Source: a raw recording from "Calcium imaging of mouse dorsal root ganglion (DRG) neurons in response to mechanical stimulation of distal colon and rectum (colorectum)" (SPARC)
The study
The authors image dorsal root ganglia (DRG) ex vivo, still connected to the colorectum, to characterise how colorectal sensory neurons respond to mechanical and chemical stimuli and where these neurons lie. VGLUT2-Cre x Ai95D mice express GCaMP6f (brighter when calcium rises) in VGLUT2 sensory neurons.

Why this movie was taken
It is one of many recordings across ganglia, mice and stimuli, not chosen for what it shows. It films the L5 DRG of mouse 20200403 (female, 16 weeks, zymosan group), widefield. The stimulus, inferred from the file name, is probably graded colorectal distension (15 to 60 mmHg); onset times are not recorded. Only a small share of a ganglion's neurons serve the colon. Top: fluorescence as deposited, reduced in size. Bottom: same field, aligned, showing each spot's rise over baseline relative to its surroundings (black none, white 4%), lightly smoothed in space and time; it hides field-wide changes, and focus shifts, movement or debris can light it up. Rings or crescents during shifts are probably dust. 175 frames, one in 12 kept, about 0.2 s apart over about 35 s (timing from this mouse's other recordings); brief events can be missed. Scale unknown.

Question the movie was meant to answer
Do any neurons in this ganglion change calcium during the recording, and if so which, when and for how long?

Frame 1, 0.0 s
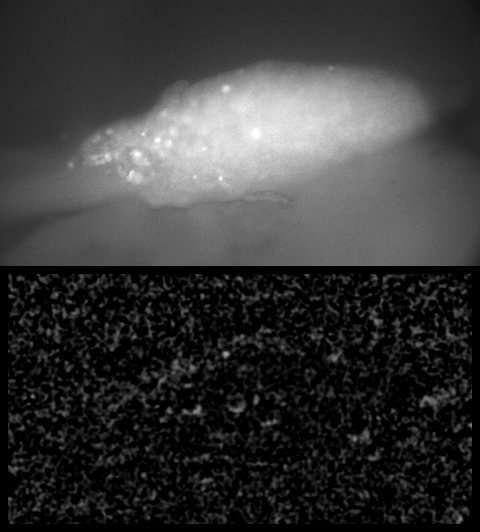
The L5 ganglion houses the cell bodies of sensory neurons whose single axon splits, one branch running to peripheral tissue and the other to the spinal cord. Stretch of the colorectal wall opens mechanically gated channels in the endings of the few colon-serving neurons. Spikes travel up the axon, and those that invade the soma open voltage-gated calcium channels, so GCaMP6f there brightens within a fraction of a second and fades as calcium is pumped out. If the stimulus is graded distension, as the file name suggests, low-threshold afferents should respond early and high-threshold ones only near noxious pressure. Zymosan, used elsewhere to sensitise colonic afferents, may have lowered those thresholds.

At present the ganglion appears largely quiet. Discrete bright somata crowd its tapered end, with a few more along its body, over a diffuse glow from neurons out of focus. Their steady brightness does not mean firing: it could reflect high GCaMP6f expression, autofluorescence, or raised resting calcium in damaged cells. The relative-rise map is mostly noise. One faint spot coincides with a bright soma near the upper edge, too weak to call a response, and the crescents mid-ganglion are probably dust.

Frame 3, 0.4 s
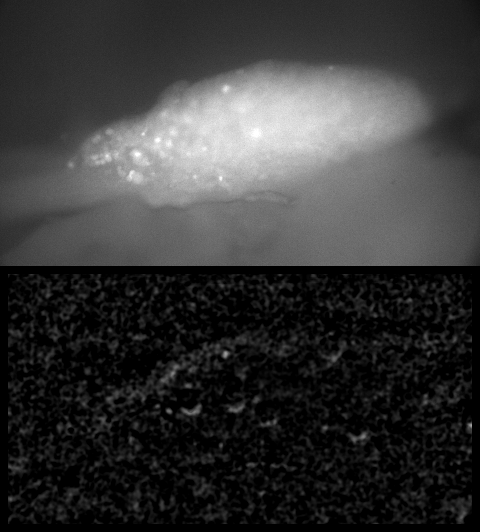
No neuron in the ganglion mounts a clear calcium response over these 0.4 s, and the somata crowding the tapered end keep the same brightness. GCaMP6f would probably have revealed a strong burst within this time, so colon-serving neurons in focus are probably not being driven hard yet, either because distension has not begun or because it is still below their threshold. A few spikes could go unseen in this diffuse glow.

The soma near the upper edge keeps its small relative rise in all three frames, so noise alone is a less likely explanation. It may hold slightly more calcium now than at its baseline, from low ongoing firing, but a faint band along the same margin suggests a slight tissue shift or focus change, which would also light up a bright cell. A later decline in that soma alone, without the band changing, would favour calcium. The mid-ganglion crescents stay put and still look like dust.

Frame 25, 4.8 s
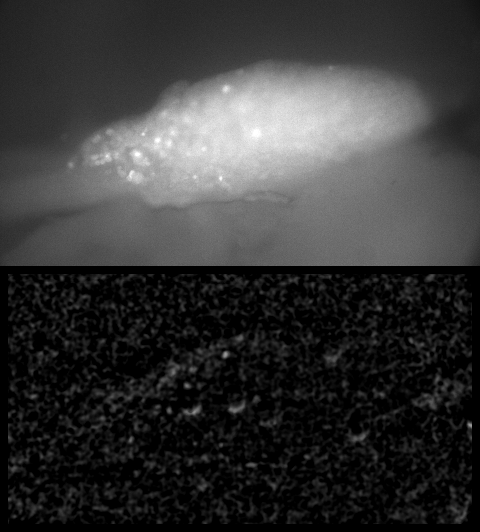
The ganglion stays quiet and motionless through these 4.4 s: no soma, at the tapered end or along the body, rises and falls as a neuron firing a burst would. That is long enough for a burst's calcium to rise and largely clear, though brief events between the kept frames could be missed. The tissue shows no measurable shift either, so nothing yet suggests that the colorectum is pulling on the nerve. Distension has probably not started, although a pressure too low to move the ganglion or recruit a neuron in focus would look the same.

The soma near the upper edge holds the same small relative rise throughout, with no trend. Calcium could stay that level only if entry matched clearance, as in steady low-rate firing. Because the nearby margin is raised with it and just as steadily, the likelier explanation is that the whole tissue now lies in a position or focus slightly different from the one the baseline represents. A diffuse patch just beyond the blunt end flickers without a lasting increase, lies outside the crowded somata and has no cell-like outline, so it does not indicate activity.

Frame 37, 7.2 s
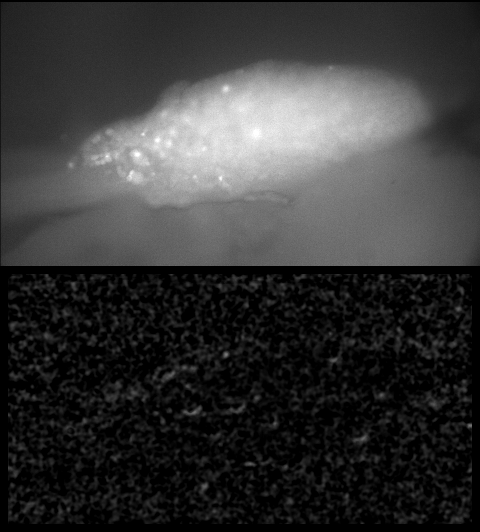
The ganglion makes its first move, a small abrupt shift at about 6.0 s, and no neuron fires with it. A thin blank border opens within one 0.2 s step and stays, which means the deposited frames were shifted back to compensate for tissue that had moved by about 0.6% of the ganglion's length, mainly sideways toward its upper margin. Before that the tissue was still, so this is a departure from rest.

The changes in relative rise are shared by neighbouring structures. The mid-ganglion crescents, the upper margin and the soma near that edge all weaken after 6.0 s and remain weaker through 7.2 s. That soma loses only a few per cent of its contrast. Calcium clearance in one neuron would not dim the margin and probable dust at the same moment, so a small change of position, perhaps with focus, explains it better.

A sudden pull that is then held is what a first pressure step in the attached colorectum might produce, but bath flow or handling could do the same. No soma at the tapered end or along the body brightens with it, so if this is a low pressure, it has recruited no colon-serving neuron in focus.

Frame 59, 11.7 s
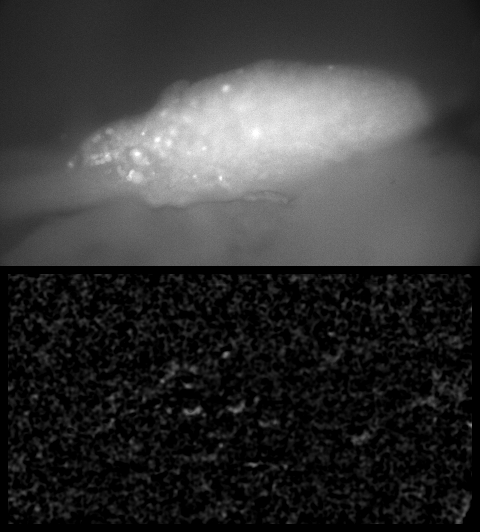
The ganglion completes its first displacement and returns to rest, and no neuron fires with either. It holds the small shift that began near 6.0 s until about 10.3 s, then moves back between 10.5 and 10.9 s as the blank border closes, and stays there at 11.7 s. The hold therefore lasts about 4.5 s. In other work on this preparation, graded distension is delivered as 5 s pressure steps (PMC6513768), so a lowest step pulling on the attached nerve would fit, though bath movement is not excluded.

The soma near the upper edge, the mid-ganglion crescents and the patch at and beyond the blunt end are all weak during the hold and regain strength together at 10.9 s. If the crescents are dust, they carry no calcium signal, so the soma brightens because it has come back to its earlier position and focus, not because it fired. Its phase is also wrong for a distension response, since it is dimmest while the tissue is displaced. No soma in the crowded tapered end or along the body brightens and fades on its own.

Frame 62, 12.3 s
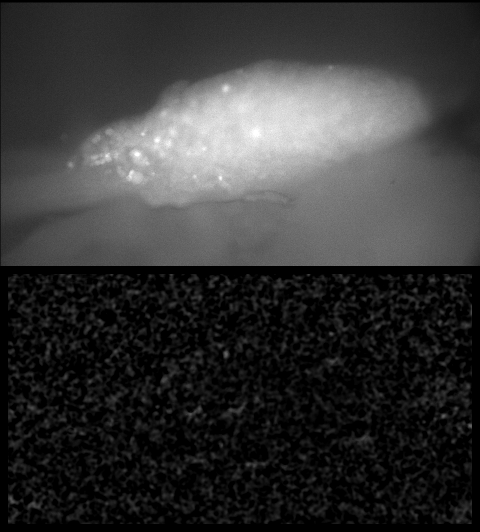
The ganglion leaves its resting position a second time, and still no neuron fires detectably. The tissue is still from 11.7 to 12.1 s. Then, within one 0.2 s step, the blank border reopens, and the mid-ganglion crescents, the streak at the blunt end and the soma near the upper edge all fade together. Each neuron clears calcium at its own pace, and DRG somata usually take longer than this after a burst, so a drop shared by probable dust, tissue edge and soma points to movement. The shift is in the same direction as the first one, mainly toward the upper margin, and already slightly larger.

Its onset comes about 6.3 s after that of the first displacement. Two quick pulls separated by a return would suit stepped distension of the attached colorectum, but two events are too few to exclude bath movement. The somata at the tapered end stay steady, giving no sign that colon-serving neurons in focus have been recruited.

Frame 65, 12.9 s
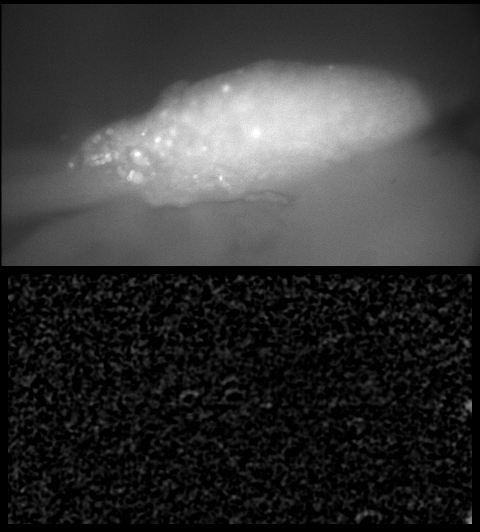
The neurons remain quiet while the ganglion completes a second pull that is larger than the first. By 12.5 s the blank border is about twice as wide as during the first displacement, and by 13 s the tissue is nearly settled, roughly 1.3% of the ganglion's length from rest. The mid-ganglion crescents return as arcs on the opposite side of their spots because the tissue has now slid further across them. A similar arc appears well outside the ganglion, where there are no DRG somata, which supports dust.

No soma at the tapered end or along the body brightens. The soma near the upper edge dims further as the tissue moves, to less than half of its earlier relative rise, which argues against low-rate firing as the cause of that rise, although slow calcium clearance in that one cell cannot be excluded.

A second, stronger pull is what a higher distension pressure would be expected to exert through the attached colorectum and nerve. If so, that pressure has not driven any neuron in focus to detectable firing.

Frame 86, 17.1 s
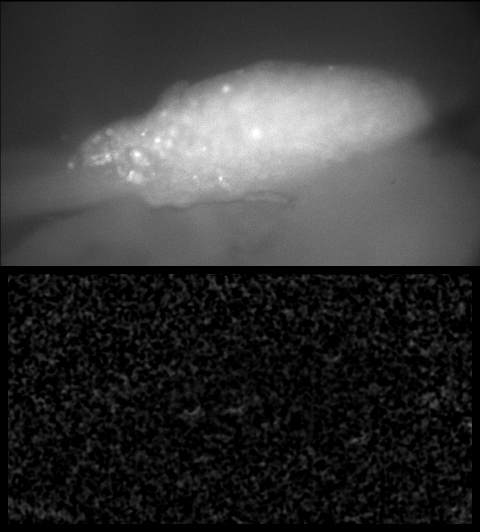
The neurons stay silent while the ganglion holds its second displacement, then returns most of the way to rest. From 13.7 to 16.9 s the tissue drifts only slightly further, and no soma in the tapered end or along the body builds or decays as calcium would after a burst. At 17.1 s it moves back within one 0.2 s step: the arcs vanish, faint ones appear on the opposite side and the blank border narrows. A small part of the displacement remains, so the recovery is incomplete.

The small isolated bright body at the very tip shows a weak, intermittent rise during the hold and loses it with the return. Its peak is about 12% above its rest level while its total light is unchanged, so the body has been brought into sharper focus and does not hold more calcium. The soma near the upper edge fades toward background during the hold and starts to regain contrast with the return, the opposite behaviour.

This hold lasts about 4.6 s, close to the first, but the pull is about 2.5 times larger. Equal durations with growing size favour stepped colorectal distension over random bath movement. Any colon-serving neurons in focus remain below detection.

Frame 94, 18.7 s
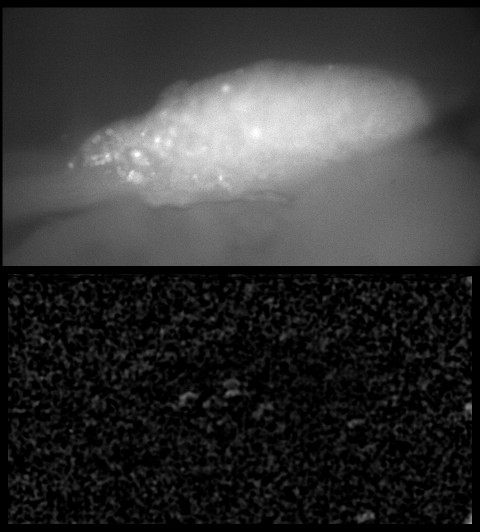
The ganglion rests briefly near its starting position, then is pulled a third time, and no neuron fires detectably with either. From 17.3 to 18.5 s the tissue is still, lying just short of its original place. The dust arcs regain the orientation they had early in the recording, and the soma near the upper edge brightens with them, along with the patch at and beyond the blunt end. At 18.7 s the tissue jumps outward in one 0.2 s step: the arcs flip, the soma drops to background and the blank border returns about one and a half times as wide as in the previous displacement.

The upper soma is thus bright whenever the tissue is near rest and dim whenever it is pulled away, as at 10.9 and 12.3 s. A neuron excited by distension should do the reverse, so a change of focus is the much better explanation.

The crowded somata at the tapered end show no rise. Onsets near 6.0, 12.3 and 18.7 s, each pull larger than the last, fit rising pressure steps in the attached colorectum better than bath flow or spontaneous gut contractions, although no pressure record confirms it.

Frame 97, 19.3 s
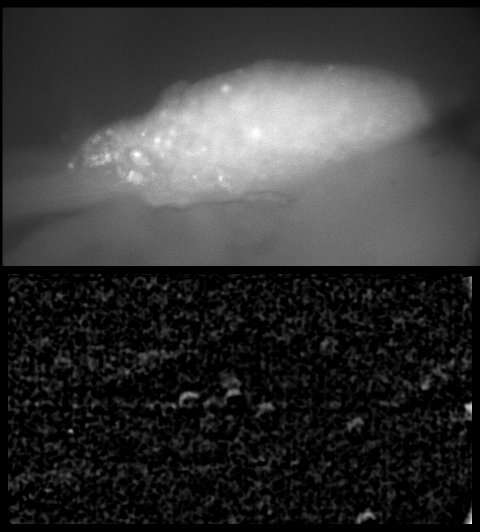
The neurons still do not fire detectably as the ganglion settles into its third and so far largest displacement. Nearly all the travel happened in the single step at 18.7 s, and from 18.9 to 19.3 s the dust arcs are almost constant, so this is already a hold. The tissue lies about 2.3% of the ganglion's length from rest, against about 1.4% in the hold from 13 to 16.9 s.

The small bright body at the very tip regains its rise, now stronger than in the previous hold, while the soma near the upper edge falls to background. A distension-sensitive neuron could brighten more at each pressure in this way. However, the tip body's peak rises by about a fifth while its total light does not increase, and cells further along the ganglion lose contrast at the same time. The tapered tip is therefore coming into focus as the body goes out of it, which suggests that the ganglion tilts or lifts as it is pulled.

The crowded somata near the tip show no cell-filling rise. If this is a third, noxious pressure step, it has not brought any colon-serving neuron in focus to detectable firing.

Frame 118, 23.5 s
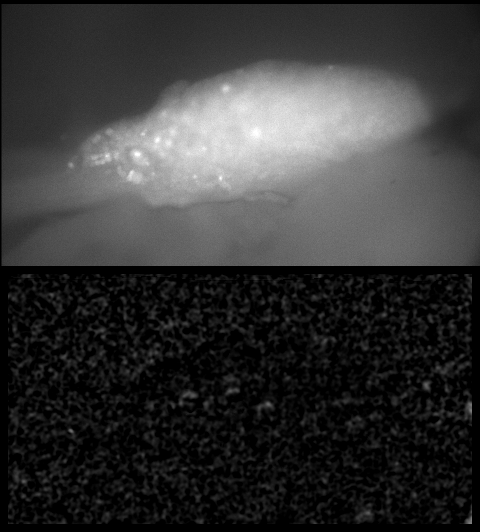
The neurons stay silent through the third hold, which lasts about 4.6 s, after which the ganglion starts back toward rest. From 19.3 to 22.9 s the displacement is almost constant, and no soma at the tapered end builds and then clears calcium. By 23.5 s the arcs have faded without flipping and the blank border has halved, so the return is still under way.

A diffuse band along the upper margin near the tapered end strengthens slightly during the hold and is lost with the arcs. It has no cell outline and lies at or beyond the tissue edge, so displacement explains it better than activity. The tip body keeps its weak rise throughout, then starts to dim at 23.5 s, again following position.

Three holds of similar length with growing displacement match 5 s steps of rising pressure, as used in this preparation (PMC6513768), much better than slow gut contractions, although the pressure itself was not recorded. Silence would not be surprising even so: in that study only 7 of 791 colorectal neurons lay in L5, all of them high-threshold.

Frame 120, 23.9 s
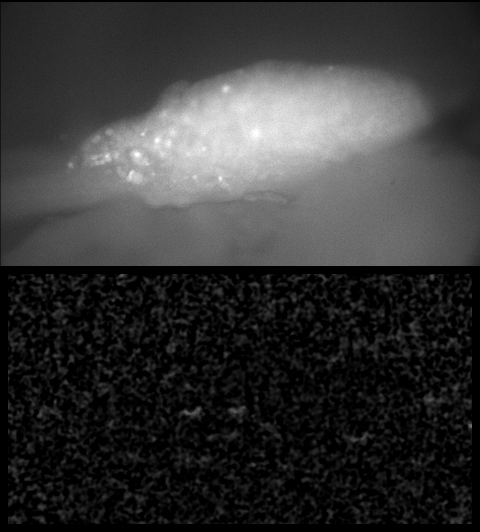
The ganglion completes the return it had begun at 23.5 s and still no neuron fires detectably. The dust arcs flip to the opposite side of their spots by 23.7 s and sharpen slightly by 23.9 s while the blank border narrows further. The tissue is near rest again but stops a little farther from it than after the second hold, so each larger pull leaves a slightly larger residue, as slack or creep in the nerve would.

The small bright body at the tip loses its rise over about half a second as the tissue moves back. DRG neurons usually need longer to clear calcium after several seconds of firing, so displacement and focus remain the better explanation.

The soma near the upper edge regains a faint relative rise as the tissue comes back, as it did after the earlier returns, and the crowded somata at the tapered end stay at background. A rise in the upper soma would count as activity only if it departed clearly from the movement, and here it does not.

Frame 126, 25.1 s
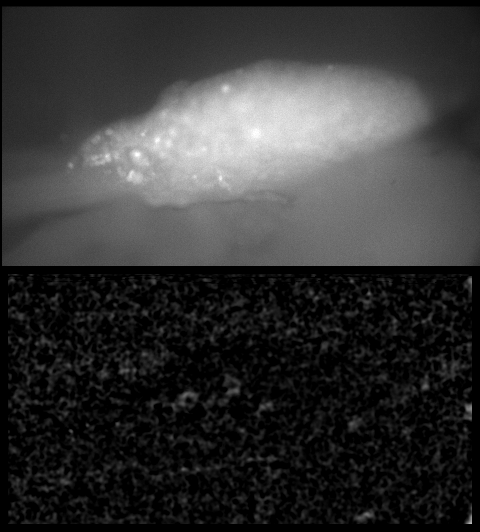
The neurons stay below detection while the ganglion pauses near its resting position, then is pulled outward a fourth time. The dust arcs keep one orientation through 24.7 s, weaken at 24.9 s, and by 25.1 s reappear broader, almost ring-like, on the opposite side of their spots as the blank upper border widens within one 0.2 s step.

The soma near the upper edge shows a faint rise during the pause, clearest around 24.3 to 24.7 s, which is gone once the tissue moves. It does not outlast the movement, so it fails the test for activity I set at 23.9 s. The tip body brightens faintly at 25.1 s, again with the tissue pulled outward.

A diffuse rise returns along the upper margin near the tapered end, without a cell outline. Fine detail along the ganglion's body also softens, so its focus changes with the pull. This onset comes about 6.4 s after the last, the same spacing as before, which fits the next pressure step in the attached colorectum, but no afferent response accompanies it.

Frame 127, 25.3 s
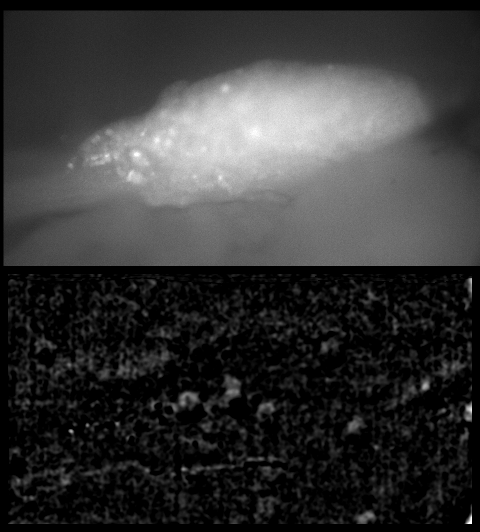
The ganglion is pulled past its previous farthest position, and still no neuron fires in a way separable from that movement. Within 0.2 s the dust arcs strengthen without changing orientation, dark shadows deepen beside them and the blank border exceeds its width in the third hold, so the tissue is still travelling.

The tip body brightens again, now joined by two fainter points among the bright somata at the tapered end. Several high-threshold colon-serving neurons recruited by one pressure step could rise together like this. However, these points are smaller than the somata around them, and a thin streak strengthens with them along the fold below the ganglion's lower margin, where no cell bodies are evident. Sharp bright features coming into focus or sliding slightly as the tissue is displaced explain both better, although weak calcium signals cannot be excluded. Activity would be supported if any of these points filled a whole soma or stayed raised after the tissue returns. The soma near the upper edge stays at background.

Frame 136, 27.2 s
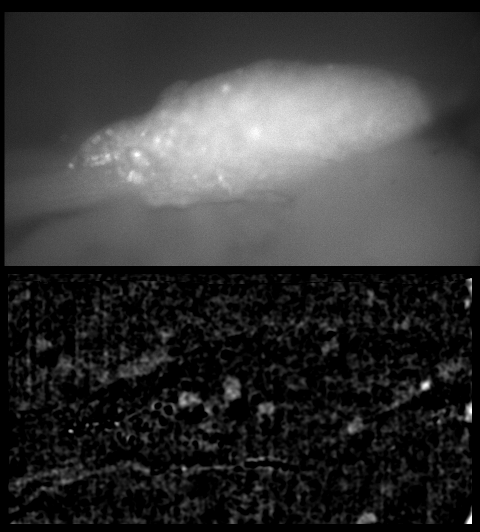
The ganglion moves slightly further and then holds its displaced position, with no neuron firing in a way separable from that movement. By 25.7 s the relative rise strengthens along several tissue edges together: the upper margin near the tapered end, the fold below the ganglion and the lower margin toward the blunt end. The rise then stays nearly level through 27.2 s, while the dust arcs keep their orientation.

A compact spot at the blunt end's margin brightens most and stays raised. A neuron under sustained drive could plateau like this, but the spot sits at the end of the margin streak and strengthens with it, so edge displacement is likelier. The tip body and its neighbouring points also hold steady. Several somata at the tapered end show thin bright rims around dark centres, whereas calcium entry would probably fill the cell body, so shift or slight defocus explains them better. The soma near the upper edge stays at background.

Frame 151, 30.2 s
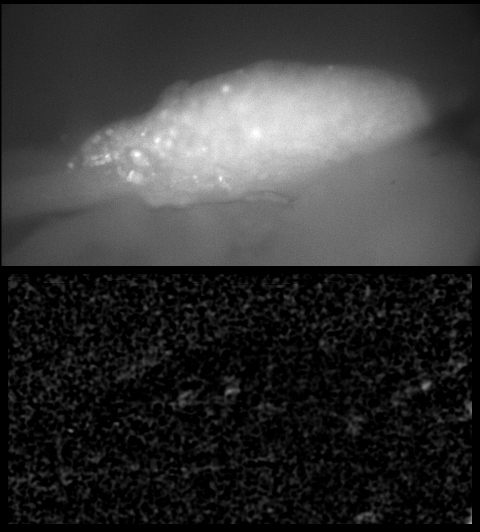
The ganglion holds its fourth and largest displacement, about 3.5% of its length, then starts back toward rest, and no neuron fires separably from that movement. Through 29.8 s the tip body, its neighbouring points, the rimmed somata and the spot at the blunt end stay level. By 30.2 s all fade together with the dust, margins and fold, as the blank border narrows and the tissue sharpens. The blunt-end spot keeps a weak remnant, but so does the dust, so it does not pass the test of outlasting the movement. Firing neurons would be expected to clear calcium at different rates.

The ganglion has now been pulled four times, near 6.0, 12.3, 18.7 and 25.1 s, each for about 4.5 to 5 s and each farther, in the ratio of about 1 to 2.5 to 4 to 6. Other work on this preparation used four 5 s steps of 15, 30, 45 and 60 mmHg (PMC6513768), so these displacements are most probably the distension itself, transmitted through the attached nerve. Perfusion or gut contractions would not be expected to grow so regularly. No colon-serving neuron in focus responds detectably to any of the four.

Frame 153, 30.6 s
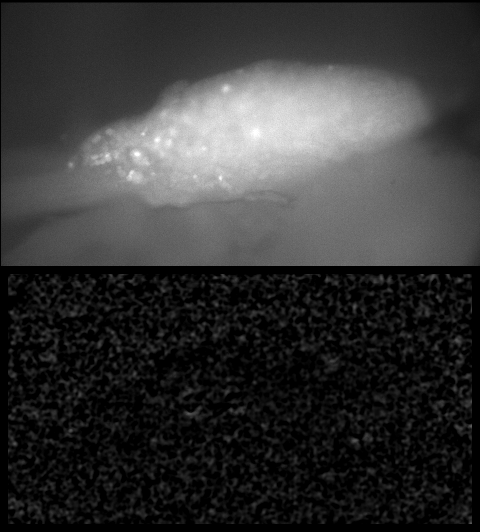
The ganglion completes its return to near rest, and no neuron is left with clearly raised calcium. The spot at the blunt end, whose remnant I left open at 30.2 s, thins to a faint streak by 30.4 s and is nearly gone by 30.6 s. The probable dust fades over the same steps and the mid-ganglion arc flips to its other side, so that spot behaved as a moving tissue edge rather than a neuron clearing calcium. The points beside the tip and the upper margin also sink to about noise level. The tip body keeps a weak rise, but the tissue too is still somewhat short of its resting place, so this does not yet separate calcium from position.

With the tissue near rest, movement hides little, making this one of the cleaner views of the somata. None of the crowded somata at the tapered end or along the body stands out, so the largest pull left no detectable lasting response in them, although weak or out-of-focus activity could still be missed.

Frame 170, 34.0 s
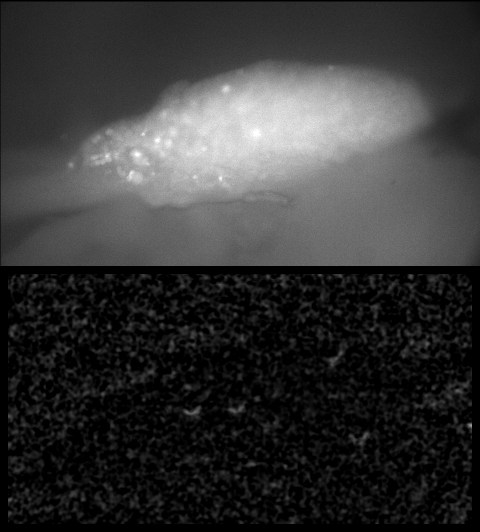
No crowded soma in the ganglion fires detectably over these 3.4 s, although the tissue is almost still. The ganglion creeps the last part of the way back: the dust arcs sharpen, then keep one orientation through 34.0 s, and the residual offset shrinks by about a third, as expected of a nerve slowly losing the stretch left by the largest pull.

The tip body keeps its weak rise until about 31.2 s and loses it by about 32 s. This lags the fast return, and slow calcium clearance after firing would look like this. However, the tissue is creeping over the same second, and the rise is no larger than the strongest chance fluctuations among other bright bodies, so it is not convincing. The soma near the upper edge recovers only slightly, as after earlier returns.

No fifth pull follows, although one was due near 31.5 s at the earlier spacing. Four growing displacements and then stillness fit a series of four distension steps that has ended, and argue against perfusion or rhythmic gut contractions. Colon-serving neurons in focus are therefore probably absent, or responding too weakly to rise above the diffuse glow, rather than undriven.

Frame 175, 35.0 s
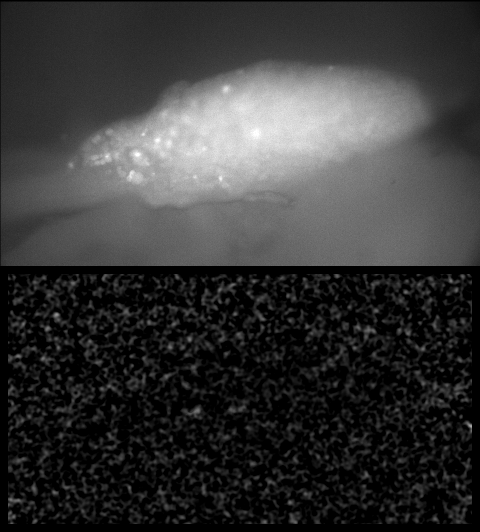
The neurons end the recording as quietly as they began, with no soma at the tapered end, at the tip or near the upper edge showing a burst-like rise during this last second. A faint, diffuse rise along the upper margin near the tapered end has no cell outline and lies where earlier displacements showed, so it does not indicate firing. The ganglion is still, resting slightly short of its original position; the dust arcs weaken only in the last frame, where the grainier map probably reflects less smoothing at the recording's end.

Over the whole 35 s, no neuron changed calcium in a way separable from tissue movement. The four growing pulls near 6.0, 12.3, 18.7 and 25.1 s make it probable that distension was delivered, although no pressure record confirms it. The silence then most probably reflects how few colorectal neurons an L5 ganglion contains: elsewhere 7 of 791, all high-threshold (PMC6513768). Neurons out of focus or firing too weakly would also be missed, and one ganglion without a responder cannot show whether zymosan altered thresholds.

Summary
Stretch of the colorectal wall excites mechanosensitive endings. The spikes travel to DRG somata, where calcium entry brightens GCaMP6f. Over 35 s no soma showed a calcium rise separable from tissue movement. The ganglion itself was pulled sideways in four quick steps, at about 6.0, 12.3, 18.7 and 25.1 s. Each was held for 4.5 to 5 s, with returns near 10.5, 17.1, 23.5 and 30.2 s, then near-stillness.

The pulls grew to about 0.6, 1.4, 2.3 and 3.5% of the ganglion's length, and each of the last three left a small residue that partly crept back. This lab's published protocol used 5 s steps of 15, 30, 45 and 60 mmHg (PMC6513768). A second distension recording of this same ganglion shows growing displacements of similar size, a confirmed distension recording from another mouse shows a similar four-step staircase, and a mucosal shear recording of this ganglion shows none. The movement is therefore most probably the distension, transmitted through the attached nerve, although pressure was not recorded here.

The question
Probably answered for neurons in focus: none can be confirmed to change calcium. A brief rise of about 2% filling a sharp soma would usually have been detected; 1% would mostly be missed, and a response locked to the movement is harder to exclude. In an L6 ganglion recorded in the same way, somata did brighten within about half a second of each large shift and took one to two seconds to fade after it, so responses can be told from movement.

The upper-edge soma was bright at rest and dim during every pull, opposite to a distension response and explained by defocus. The tip body brightened during the last three holds, but its peak rose by up to 28% while its total light did not increase, which is sharper focus. Its weak remnant until about 31.2 s is the only trace left open, and it is within chance fluctuation. Silence is expected here: only 7 of 791 colorectal neurons lay in L5 in earlier work, all high-threshold (PMC6513768).

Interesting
1. The ganglion reports distension mechanically. I am fairly confident. The shifts could supply the missing onset times for this and similar recordings. Aligning them with a pressure log, and repeating with the nerve slackened, would test it. Nerve tension itself might also excite axons or somata, a confound worth excluding.

2. The ganglion changes focus as it is pulled: the tip sharpens while somata along the body lose a fifth to a third of their contrast at the fourth step. This suggests tilt or lifting, with moderate confidence. It can mimic graded responses in bright cells. A calcium-insensitive second fluorophore, or repeated distension with lidocaine on the colorectal endings, would separate firing from movement.

3. Steadily bright somata cluster at the tapered end. They could have high GCaMP6f expression, autofluorescence or calcium overload from dissection damage, or simply lie in focus. I am confident of the clustering, not its cause. A focal stack, a viability dye and a final high-potassium challenge would distinguish these and show which cells can respond.

